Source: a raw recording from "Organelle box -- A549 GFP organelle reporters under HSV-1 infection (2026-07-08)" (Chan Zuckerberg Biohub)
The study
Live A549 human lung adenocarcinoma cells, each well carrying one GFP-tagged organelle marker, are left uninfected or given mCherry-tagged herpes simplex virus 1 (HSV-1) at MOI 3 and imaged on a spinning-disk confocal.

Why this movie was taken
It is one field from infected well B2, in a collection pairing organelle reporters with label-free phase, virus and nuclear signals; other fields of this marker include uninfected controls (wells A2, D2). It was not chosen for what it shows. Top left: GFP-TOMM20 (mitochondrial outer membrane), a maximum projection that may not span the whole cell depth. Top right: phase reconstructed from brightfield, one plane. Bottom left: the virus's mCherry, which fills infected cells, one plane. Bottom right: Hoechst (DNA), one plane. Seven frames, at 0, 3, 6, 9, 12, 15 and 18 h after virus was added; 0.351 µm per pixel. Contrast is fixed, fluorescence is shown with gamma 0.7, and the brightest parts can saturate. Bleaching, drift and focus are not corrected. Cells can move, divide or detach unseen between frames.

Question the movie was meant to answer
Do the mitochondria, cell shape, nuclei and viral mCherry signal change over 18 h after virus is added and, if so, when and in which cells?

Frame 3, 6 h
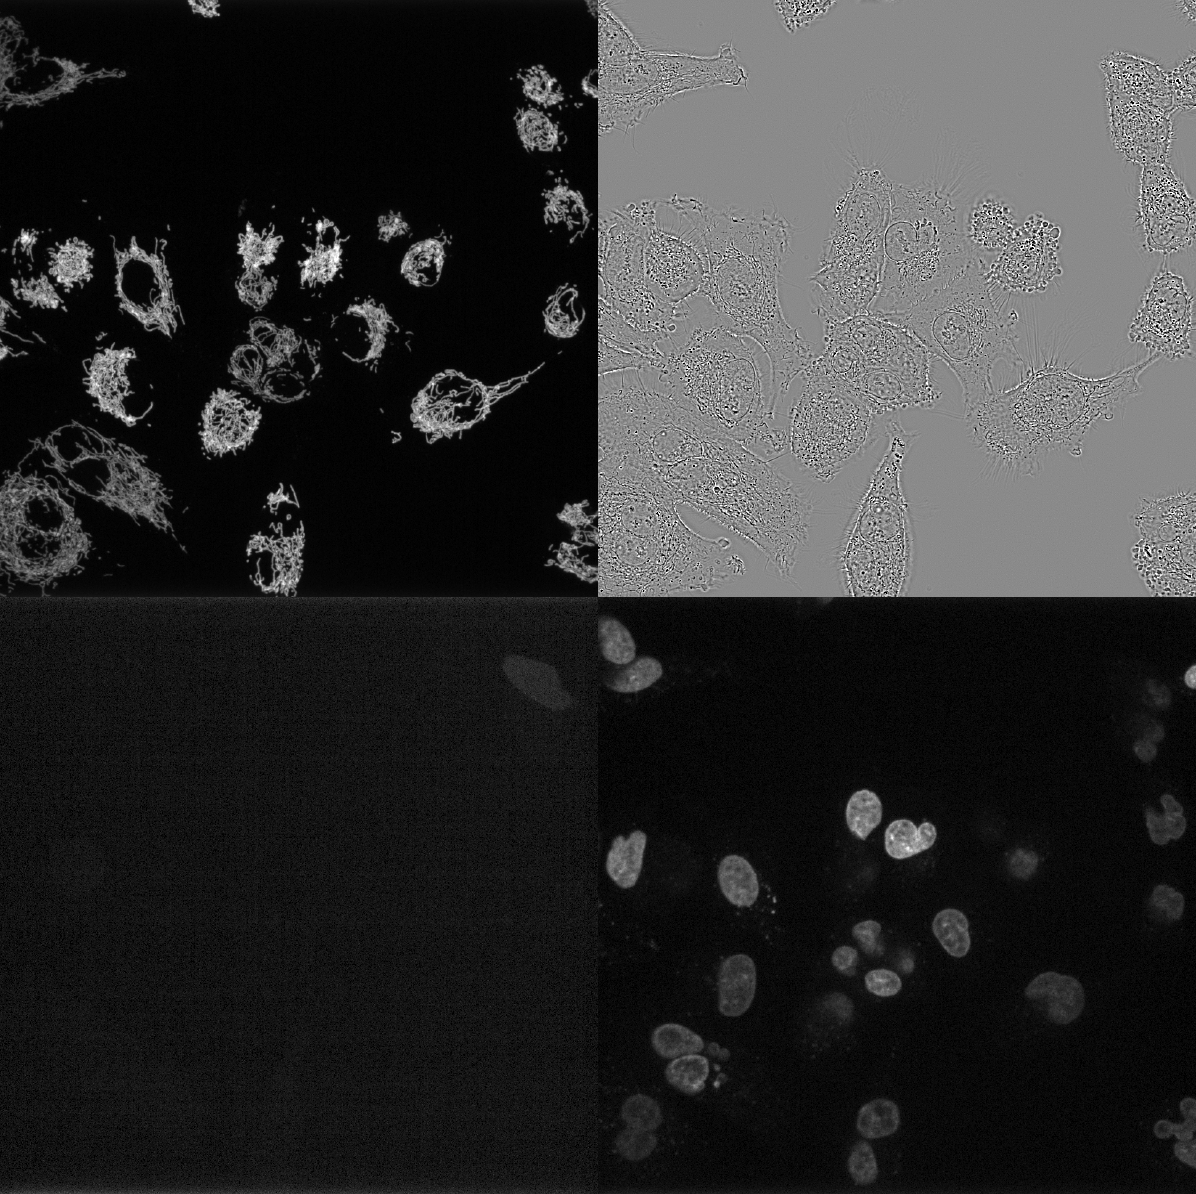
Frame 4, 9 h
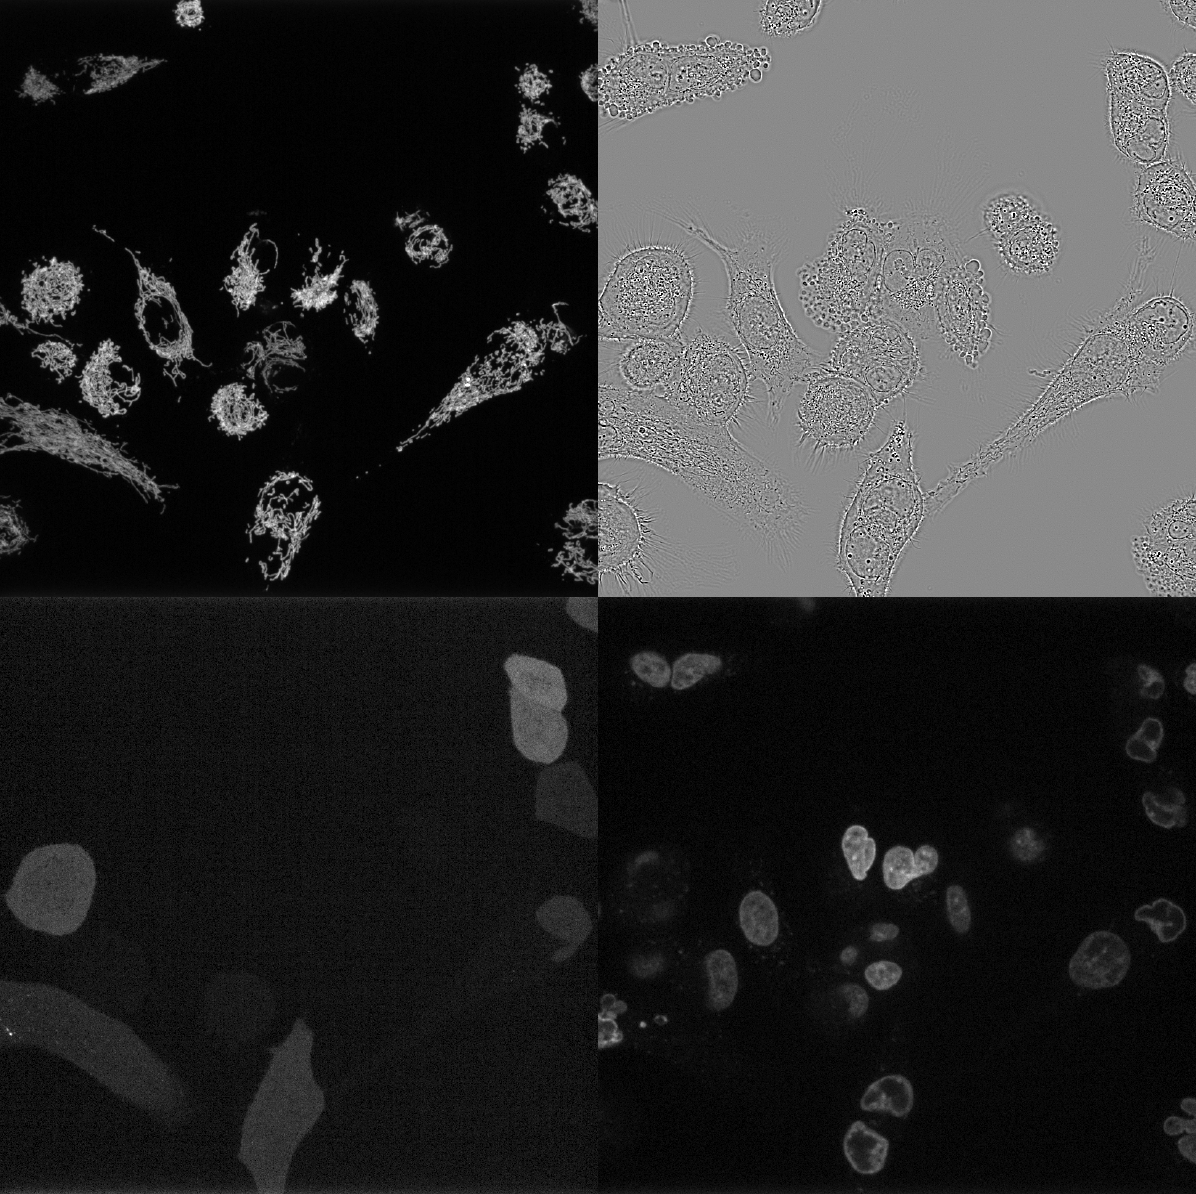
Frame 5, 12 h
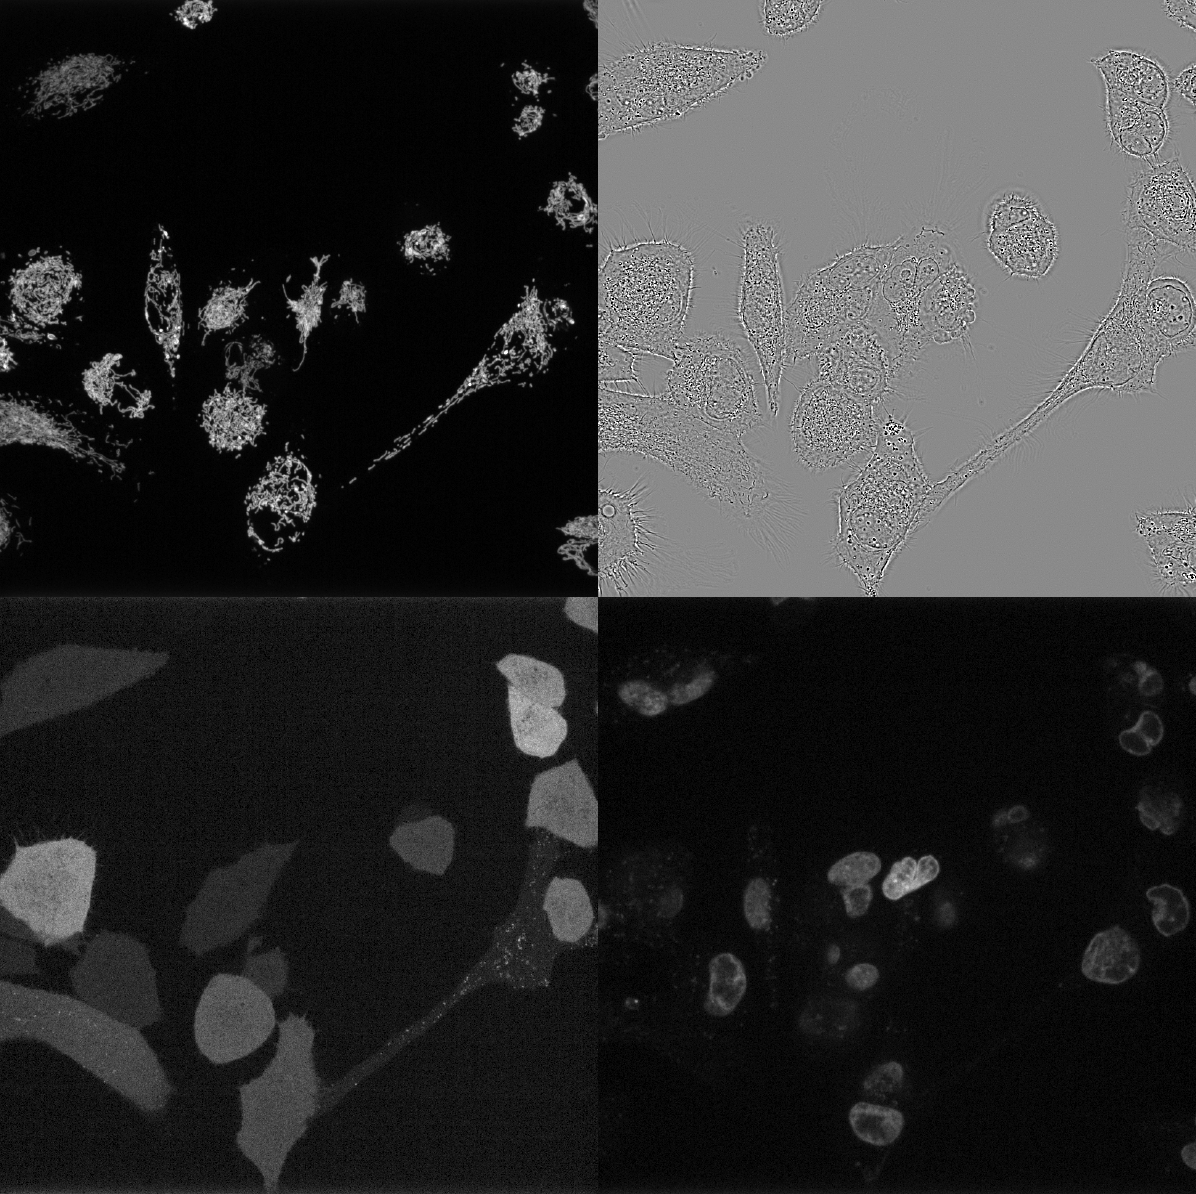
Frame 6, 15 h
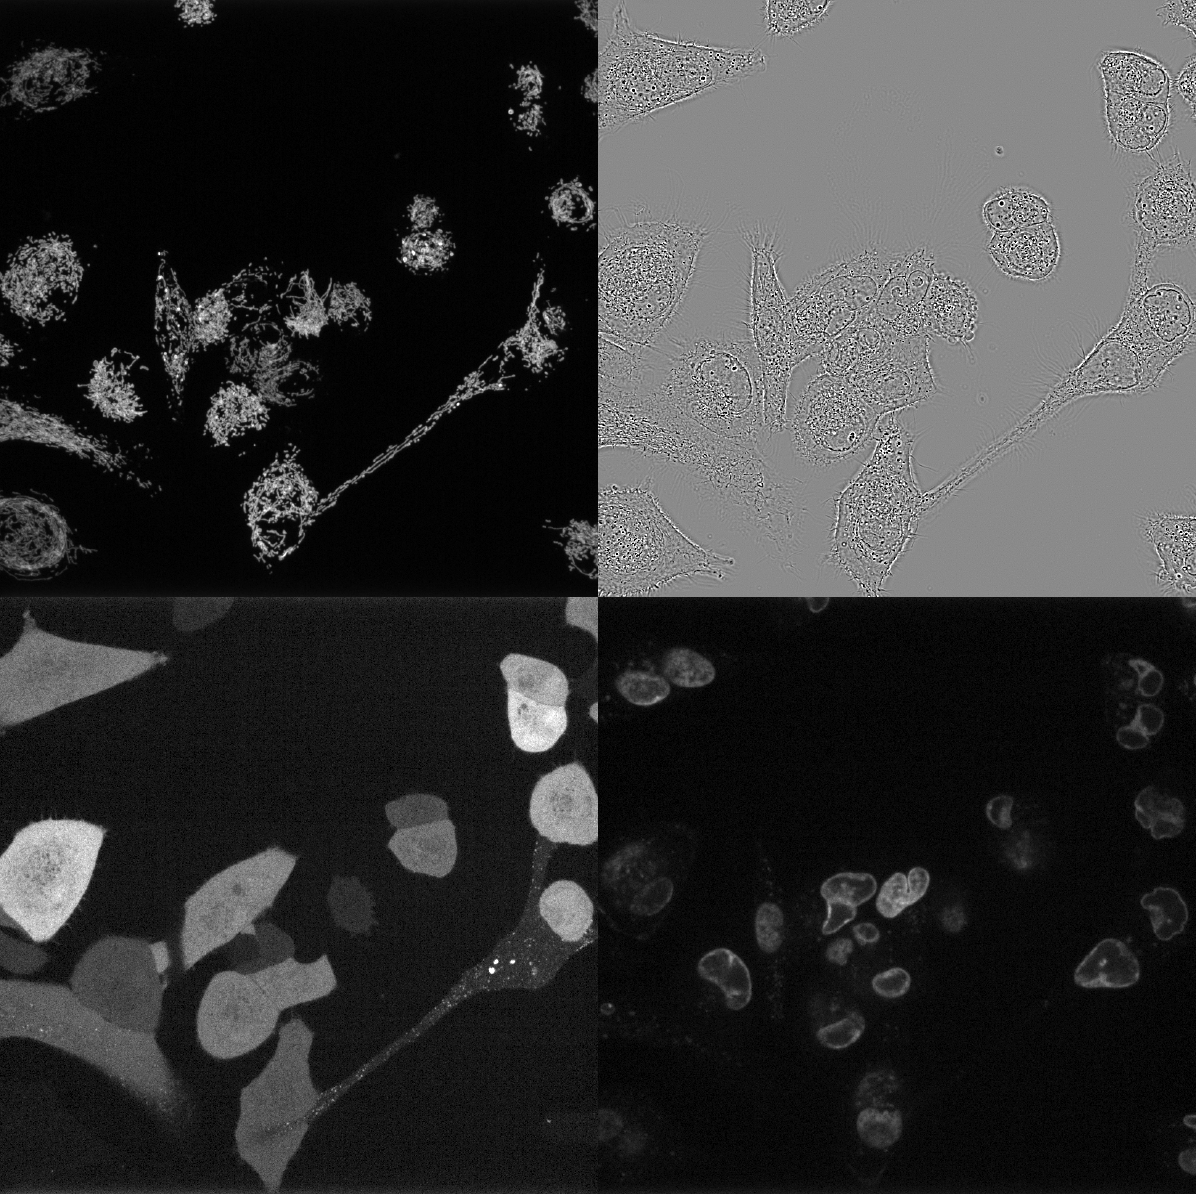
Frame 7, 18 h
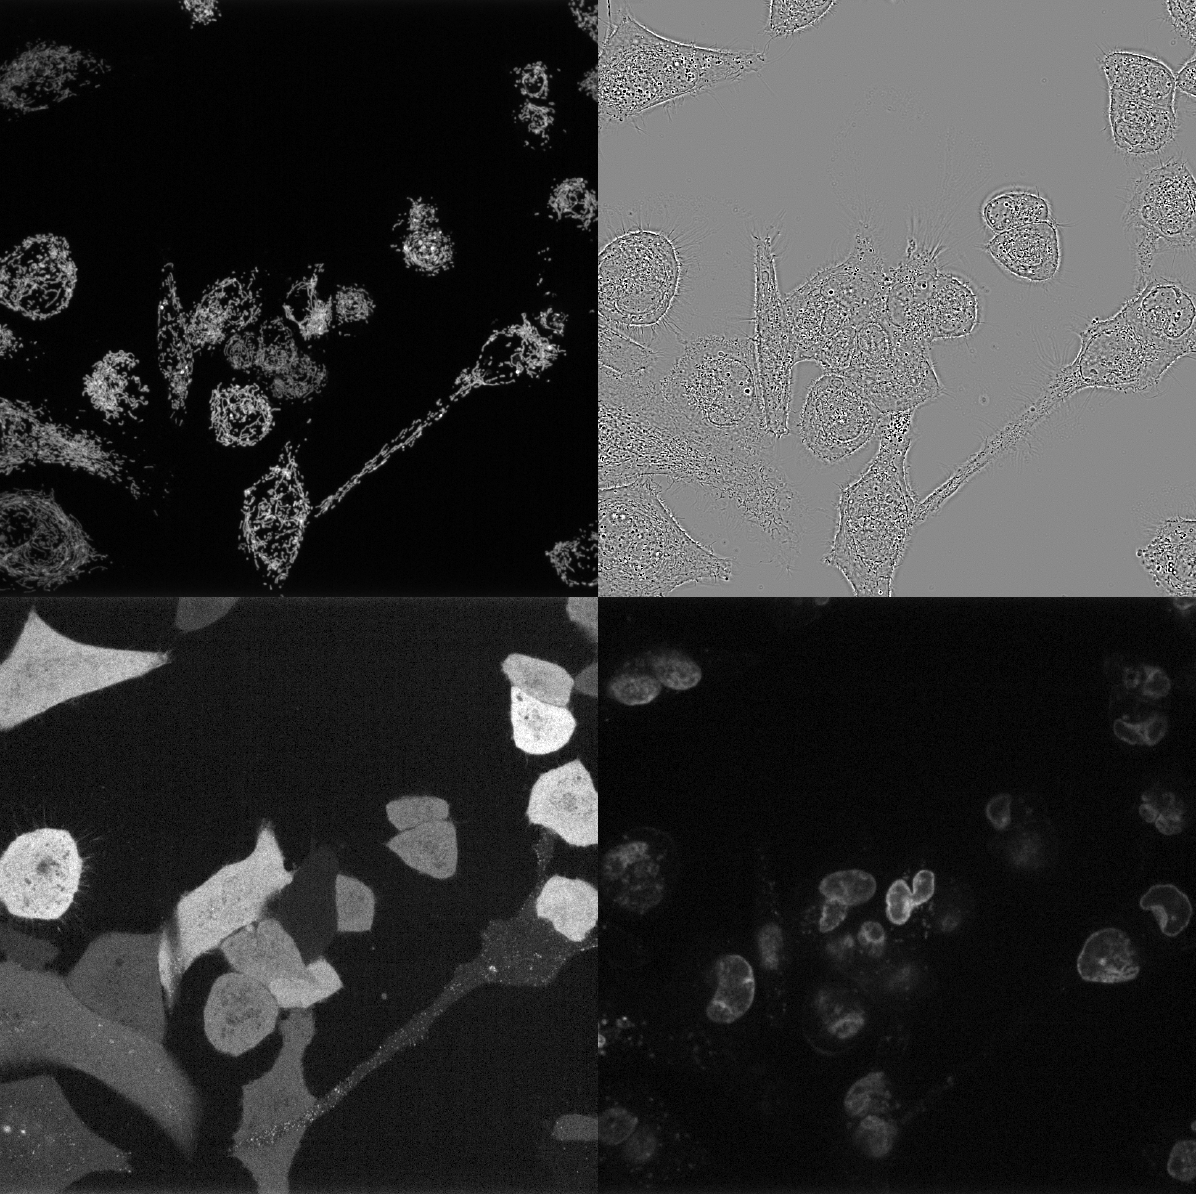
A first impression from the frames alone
An infected cell's process, loaded with mitochondria, lengthens toward the lowest cell and persists as an apparent bridge. Seen: the cell elongates at 6-9 h. By 12-18 h a thin straight process holding TOMM20 segments and weak mCherry runs to the edge of the lowest cell. Its tip appears to lie beyond the area this cell's mitochondria occupied at 0-3 h, so a simple trailing tail, as the notes describe it, may not fully explain it. mCherry stays weak in the process and brighter in the lowest cell, which argues against free cytoplasmic continuity. Known: alphaherpesvirus US3 kinases can induce long actin- and microtubule-containing projections linked to cell-to-cell spread. Inference: this could be such a projection, a tunnelling-nanotube-like contact or a tail that failed to retract. An early unseen contact with the lowest cell could also have drawn it out.

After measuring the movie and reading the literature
Infected cell's long arm apparently passes beneath neighbour
In herpes-infected lung cells, one cell grew a long arm filled with mitochondria that reached an infected neighbour and, instead of joining it, appears to have run across that cell, probably underneath, until its tip showed on the far side, while the arm owner's nucleus stayed nearly still.

What cannot be tested comes first: mCherry is one plane, frames are 3 h apart, uninfected fields are near confluent and lack mCherry, and there is no mutant virus. "Beneath", mechanism and viral cause are inference. The count is one process in one cell.

The process is real. At 3-6 h its owner is broad and its only mitochondrial process points away from the lowest cell. Between 6 and 9 h the nucleus moves 19 µm up and right while a process reaches the lowest cell, 19-28 µm beyond the former filopodia and lamella. It is therefore not only a tail, though contact in the unseen gap could have drawn it. From 9 to 18 h the nucleus shifts only 3-4 µm per frame, yet nucleus-to-tip distance rises from 77 to 120 µm, with tips read by eye.

The apparent bridge looks more like a crossing. At 15 h a darker band enters the lowest cell in line with the process. At 18 h it carries the same puncta and ends in a nub beyond the far edge. A blind scan of straight lines inside that cell puts the six darkest on the band at both times, but not at 9 or 12 h. At 18 h, 13 of 16 puncta lie in the band, 126 of 754 µm².

Results against or weak: puncta are not clearly enriched at 15 h; a bright-pixel test failed its threshold; the line test also gives low values in other, often merged, components; and filopodia at the far edge at 9-12 h blur when the tip passed. Maximum projection could make separate mitochondria seem joined, but the band is in the single-plane mCherry, which no projection or averaging made. A focal change could reveal a band already there; edge sharpness shows no steady shift. Display gamma was undone before measuring.

The mCherry step at the junction argues against an open bridge. Early extension preceded clear viral mCherry and DNA margination in this cell, so a US3-type cause is possible but unsupported here.

The thin crossing did not recur in five other movies. One cell pair in another infected well shows a broader overlap with a tip past the far edge.

No paper accompanies the record. Nearest is PMC13059447: long, substrate-free pseudorabies nanotubes with mitochondria. What remains new is one apparently attached process that crosses its neighbour. The archive's existing 3D phase and GFP stacks could test it.

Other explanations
1. Pure retraction tail: nucleus moved 19 µm away at 6-9 h, so it contributes; does not give a tip 19-28 µm past the old margin or a path across the lowest cell. About 10% as sole account.
2. Tether drawn out by early contact with the lowest cell: no contact seen at 6 h, possible in the unseen 6-9 h gap. About 15-20% as the starting event; leaves the band unexplained.
3. Tunnelling nanotube or open bridge: against it, sharp mCherry step at 9 and 12 h, width about 4 µm, apparent attachment, and crossing. About 7%.
4. Puncta and dark structure inside the lowest cell (nuclear shadow, aligned organelles, deep fold): the band overlies a nucleus in projection, but a nuclear shadow would not align with the process, carry its puncta or end outside the cell. About 13%.
5. Lowest cell crawls onto a stationary process: its footprint changes little (about 770-830 µm² at 9-18 h) and covered the area before the band appeared, but with one plane its height change is unseen. About 10%.
6. US3-type virus-driven projection: untested. Most 6-9 h extension came while this cell's viral mCherry was near background and its DNA not marginated, though viral kinases may act before the reporter shows. About 25% as a main cause.
7. Ordinary motility of sparse A549 cells: not excluded.

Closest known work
Nearest: PMC13059447 (opened, passages read): pseudorabies virus and its US3 kinase induce filaments over 100 µm, stable for hours, with tubulin, mitochondria and viral puncta, in SK-N-SH cells. Same: long, stable, mitochondria- and puncta-bearing process after alphaherpesvirus infection. Differs: those do not touch the substrate and connect cells; this one looks attached and passes its neighbour; other virus and cell type.
PMC10456791 (opened, passages read): HSV-1 induces nanotubes of at least 5 µm in 20-40% of corneal epithelial and Vero cells at 24 h, <5% uninfected; fixed cells, no crossing beneath cells in the passages read.
PMC5850386 (opened, passages read): review; US3/PAK cell projections. PMC13431605 (opened, passages read): HSV-1 US3 and actin. PMC13232226: not opened, abstract opening only.
Searches for protrusions beneath neighbours or underlapping migration gave no herpesvirus match. Left as new: one live example of a process continuing across, apparently beneath, an infected neighbour.

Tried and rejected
Phase cross-correlation for drift gave nonsensical shifts and automatic footprints were uninformative. The first puncta count's outside area (2,112 µm² cell) was merged with neighbours and is replaced. Bright-pixel fraction at 18 h, 0.039, did not exceed the random-line 99th percentile, 0.043. Puncta at 15 h: 1.6 against 1.4 per 100 µm², 2 in 114 against 4 in 643 µm². The hand-chosen path ranks only in the lowest 1.7% (15 h) and 0.4% (18 h), and 14% at 12 h. The line test is not specific across cells: of the 10 components at 15 h and 8 at 18 h, 6 of 10 and 6 of 8 contained some lines below 0.77, some with impossible negative ratios from a poor local background, so it is used only within the lowest cell. Mitochondria inside the band could not be told from the lowest cell's own.

